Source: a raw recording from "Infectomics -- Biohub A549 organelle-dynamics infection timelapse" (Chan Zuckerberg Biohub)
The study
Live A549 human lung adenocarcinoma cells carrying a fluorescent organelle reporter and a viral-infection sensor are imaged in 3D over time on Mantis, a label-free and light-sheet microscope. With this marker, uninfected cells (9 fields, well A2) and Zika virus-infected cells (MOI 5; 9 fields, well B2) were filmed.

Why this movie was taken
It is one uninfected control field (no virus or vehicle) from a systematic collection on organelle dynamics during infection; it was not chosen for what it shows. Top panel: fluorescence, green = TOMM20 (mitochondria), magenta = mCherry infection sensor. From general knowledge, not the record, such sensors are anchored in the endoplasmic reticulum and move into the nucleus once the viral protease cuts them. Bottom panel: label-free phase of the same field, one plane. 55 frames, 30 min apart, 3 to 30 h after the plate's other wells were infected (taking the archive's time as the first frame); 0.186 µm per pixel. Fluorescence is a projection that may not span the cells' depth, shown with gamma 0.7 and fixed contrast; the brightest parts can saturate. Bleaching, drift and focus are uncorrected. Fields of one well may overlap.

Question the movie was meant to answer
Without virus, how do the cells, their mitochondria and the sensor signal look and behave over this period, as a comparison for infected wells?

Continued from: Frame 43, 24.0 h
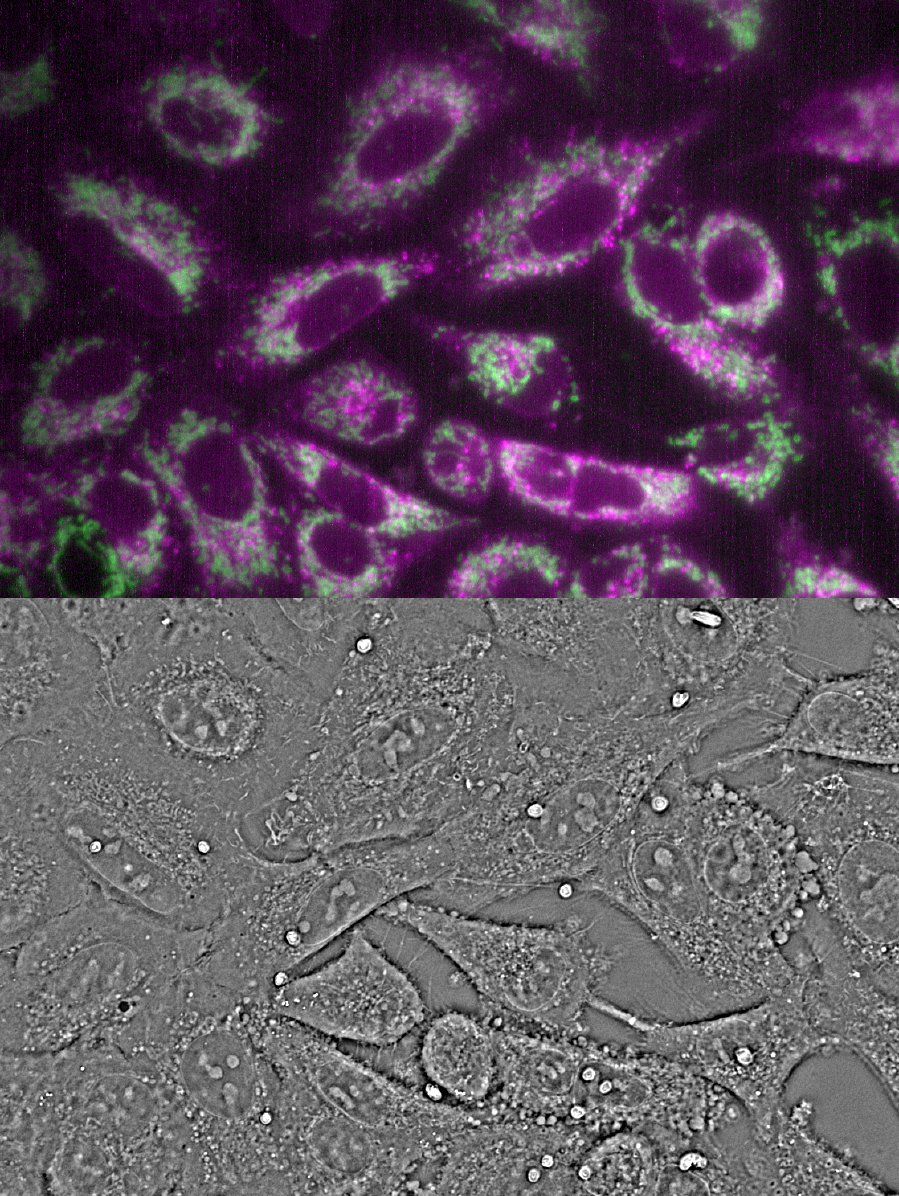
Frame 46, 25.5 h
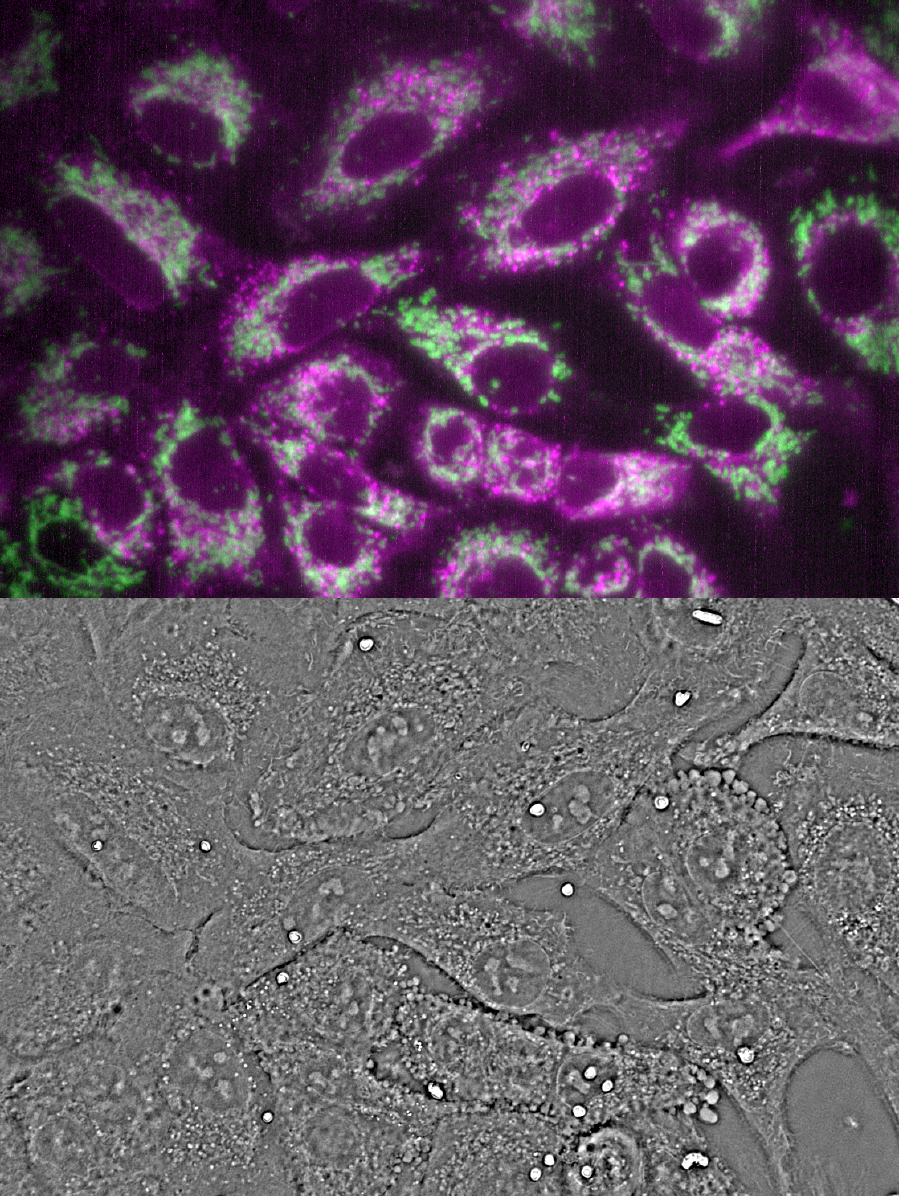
The two recent divisions resolve into interphase, and I see no new one completed, but the large, sensor-poor cell at the right edge has lost its smooth nuclear outline and nucleoli by 25.5 h while still flat, probably entering mitosis. Both daughters of the cell with thick, short mitochondria spread, the left one extending a lamella over the gap's left arm. About 2 h after division both still carry coarse, short mitochondria, whereas mitochondria usually re-elongate around cytokinesis (PMC8595210), so this is probably a lasting state of that lineage rather than unfinished mitotic fission. The neighbouring pair, refractile at 24 h, flattens within 30 min; by 25.5 h mitochondria surround nuclei holding diffuse sensor.

The pressed 21 h sisters stay compact and bleb along the gap. Mitochondria cross the left one's nuclear area again, while the right one's pile at its far end.

The elongated cell stretches downward, mitochondria ahead of its nucleus, and the upper left cell's ring becomes a one-sided cap again. The older daughter blebs vigorously.

In the lower left corner, a sensor-poor cell has a correspondingly dark nucleus, supporting the idea that nuclear haze partly follows expression level. The former spindle cell spreads from the right edge into a sensor-rich triangle.

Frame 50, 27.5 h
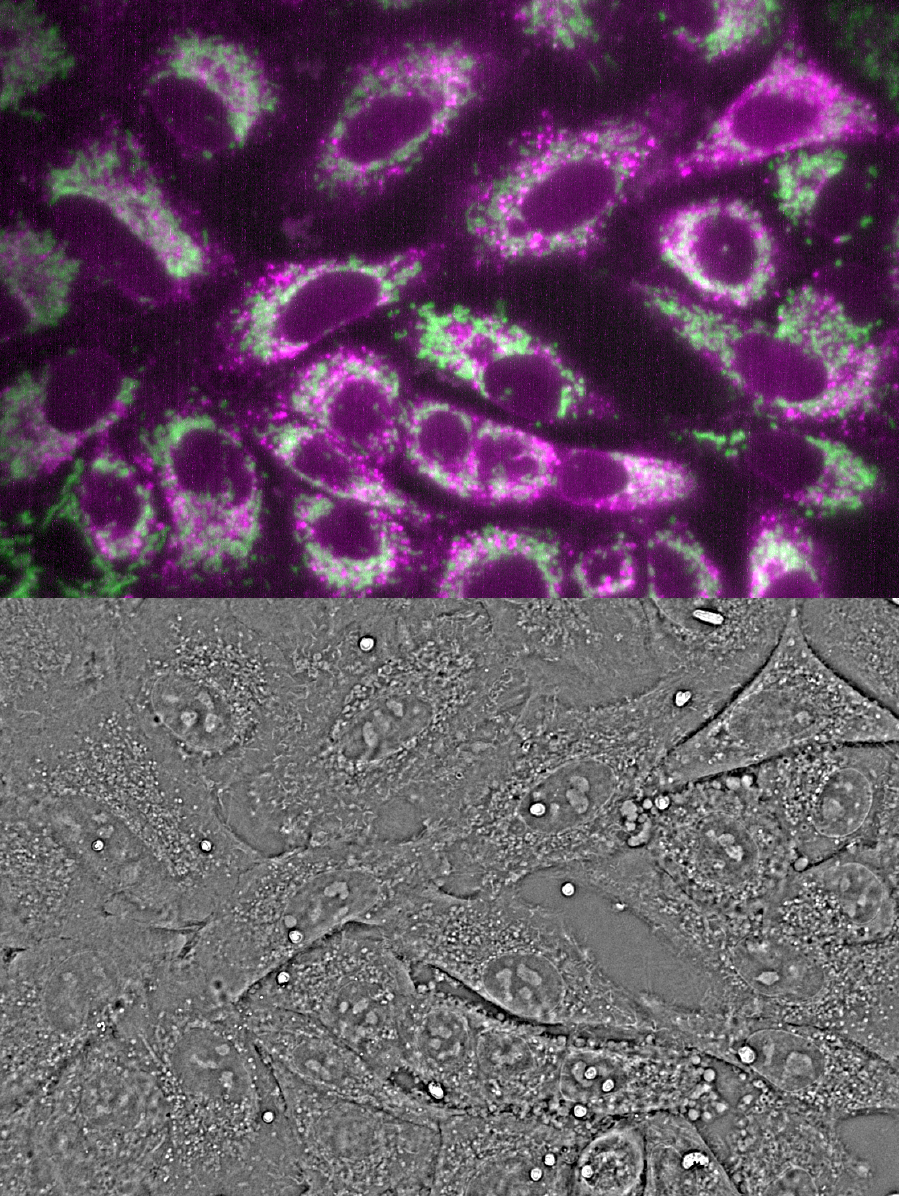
The large, sensor-poor cell at the right edge divides rapidly: it rounds by 26 h with mitochondria circling a clear centre, and is two compact daughters by 26.5 h. They respread by 27 h, and by 27.5 h phase shows nuclei with nucleoli while mitochondria pile to one side. Their nuclei stay darker in sensor than nearby ones, as their mother's was, supporting the view that nuclear haze scales with expression level.

The elongated cell shifts its nucleus about 20 µm toward the lower right, into the mitochondria that had led it. These now surround the nucleus, while threads trail behind. The coarse-mitochondria cell below also moves right, leaving a short mitochondrial file behind, as cells cover much of the lower-right gap.

The older daughter's blebbing finally wanes from 26.5 h, leaving mainly one cluster at its upper left; contact with the respreading daughters may help quiet it. A small spot appears over its nucleus and persists, possibly an overlying vesicle. The former spindle cell, the sensor-rich triangle at the upper right, holds a broad shape with concave, probably tense edges.

Sensor and TOMM20 both brighten across the field, as in other uninfected fields, so this is probably not a response of particular cells.

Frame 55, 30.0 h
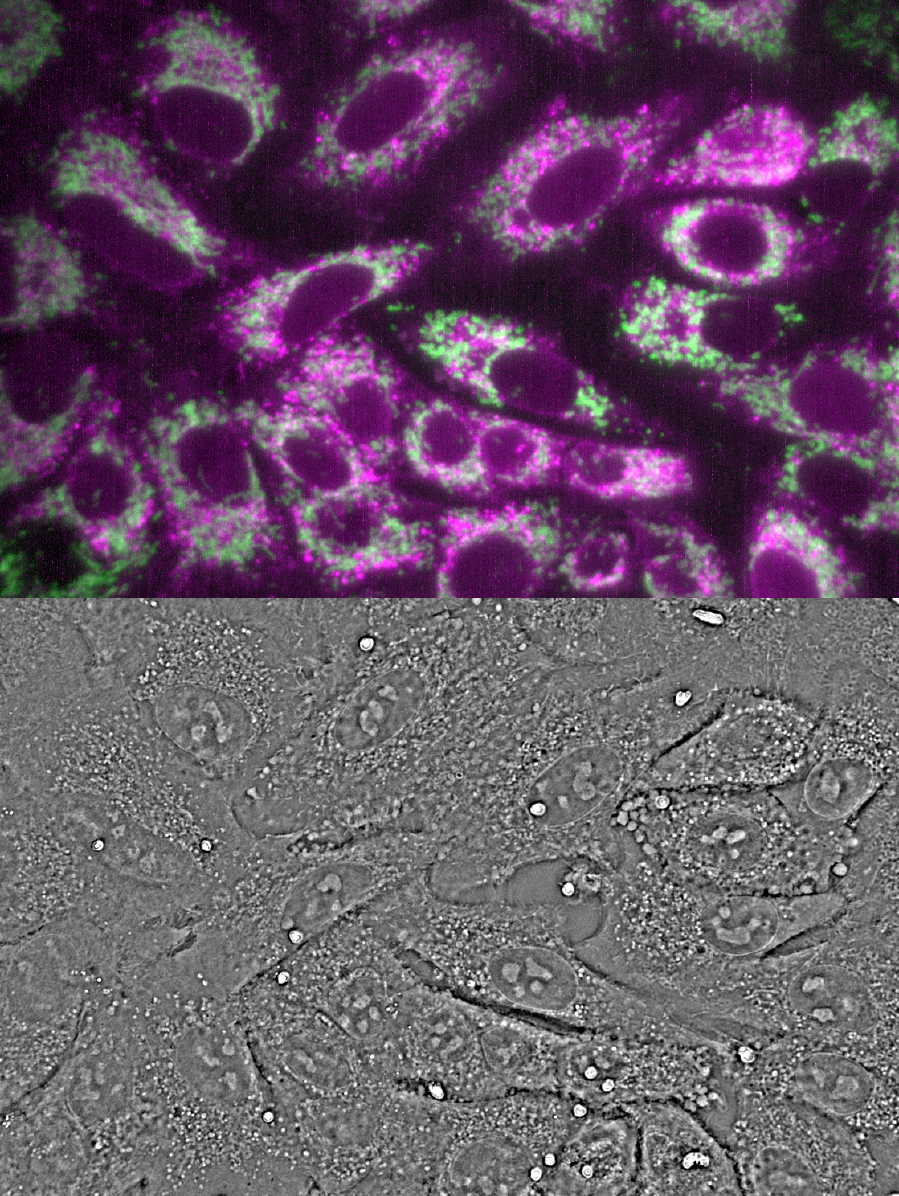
The remaining gap is being filled by cell movement, with no new division visible. The lower daughter of the sensor-poor cell crawls leftward, its nucleus moving about 23 µm in 2.5 h between the older daughter and the elongated cell. Its mitochondria lead, and its lamella covers much of the gap. The elongated cell shifts toward the lower right and withdraws its trailing threads by 30 h. About 3.5 h after division, the crawling daughter's mitochondria look short and coarse, while its nucleus stays darker in sensor than the elongated cell's, again consistent with lower expression. The lineage with coarse mitochondria below keeps them too, about 6.5 h after its division.

The former spindle cell holds its triangular shape until 29.5 h, then loses its upper tip and recoils into a compact lens, probably because tension broke an adhesion, as in its earlier recoils. Mitochondria and sensor then obscure its nucleus; early mitotic rounding remains possible. The older daughter's nuclear spot is gone by 28.5 h, so it was transient, and its mitochondrial ring persists.

Through 30 h, this uninfected sheet shows no general mitochondrial collapse or field-wide sensor shift into nuclei. Infection readouts must therefore exceed its division, migration and expression-related variation.

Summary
These A549 cells form a motile, proliferating epithelial sheet in which cytoskeletal reorganisation repeatedly repositions mitochondria without visibly collapsing their network. From 3 to 30 h, at least 14 divisions and lamellar crawling turn a gapped layer into a nearly closed sheet. Flat cells typically round onto retraction fibres and divide within about an hour (first by 7.5 h, last seen by 26.5 h). Mitochondria surround the chromosome region, are shared between daughters, then often gather on the side of each nucleus away from its sister before spreading again. This probably follows the centrosome and microtubules.

Migrating cells often carry mitochondria ahead of the nucleus, but nuclei also overtake them, leaving trailing files (19 to 23 h). The spindle cell reverses and recoils between 9.5 and 16 h, rounds, spreads into a triangle by 25.5 h and recoils again by 30 h, so rounding and dense signal need not mean death. Interphase nuclei keep a faint, cell-specific sensor haze, whereas the main sensor signal remains cytoplasmic and punctate.

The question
Without virus, cells migrate, bleb and divide. Their mitochondria remain mostly tubular in interphase, shifting between rings, caps and threads, with some coarse or short forms. Diffuse sensor is present in nuclei from 3 h, falls when the envelope breaks down (19 h), and returns in daughters within about 30 min, at roughly one to one and a half times the mother's level. There is no field-wide nuclear shift by 30 h.

Two infected fields from the same plate look different: nuclei begin to brighten by about 10.5 h, and by 17.5 h the brightest smooth nuclear signals are two to three times those in three uninfected fields. Division alone therefore gives only a weak imitation of the nuclear readout, although rounding, blebbing and compaction could still be mistaken for damage.

The movie answers this clearly for this field's visible behaviour. Other fields of the well agree on the sensor but may overlap this one, so they are not replicates. Nuclear haze may include out-of-plane sensor, and blur affects thin threads. Both channels fade and then brighten together in the uninfected fields checked, especially after 24 h, so absolute brightness is not a safe measure of biology here.

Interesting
One daughter blebs for about 18 h (8.5 to 26.5 h), while its sister soon flattens. Unequal cortical contractility or weak adhesion could explain this. The duration is fairly certain, the cause unknown. Track sister pairs with myosin and membrane reporters, then inhibit ROCK.

Some cells carry thick, short mitochondria before division, and one lineage keeps them from about 17.5 h through its division to 30 h, about 6.5 h afterwards. The daughters of a sensor-poor cell look similar at 30 h. This could be an inherited fission–fusion state, stress or high TOMM20 reporter expression. The shape is fairly certain, inheritance speculative. Follow lineages with a matrix dye and membrane-potential probe, and test Drp1 inhibition.

By 30 h, phase-bright granules are more abundant than at 3 h. Here much of the rise may come from the filling sheet, but they also increase by about a third in two uninfected fields that were already well covered. Sensor puncta rise too, mostly after 24 h with the general brightening, and little or inconsistently once scaled to cell brightness. Lysosomal build-up, lipid storage or crowding are possible; confidence is moderate for granules, low for puncta. Quantify puncta per cell in 3D with LAMP1 and lipid-droplet labels, comparing densities, fresh medium and unilluminated wells.

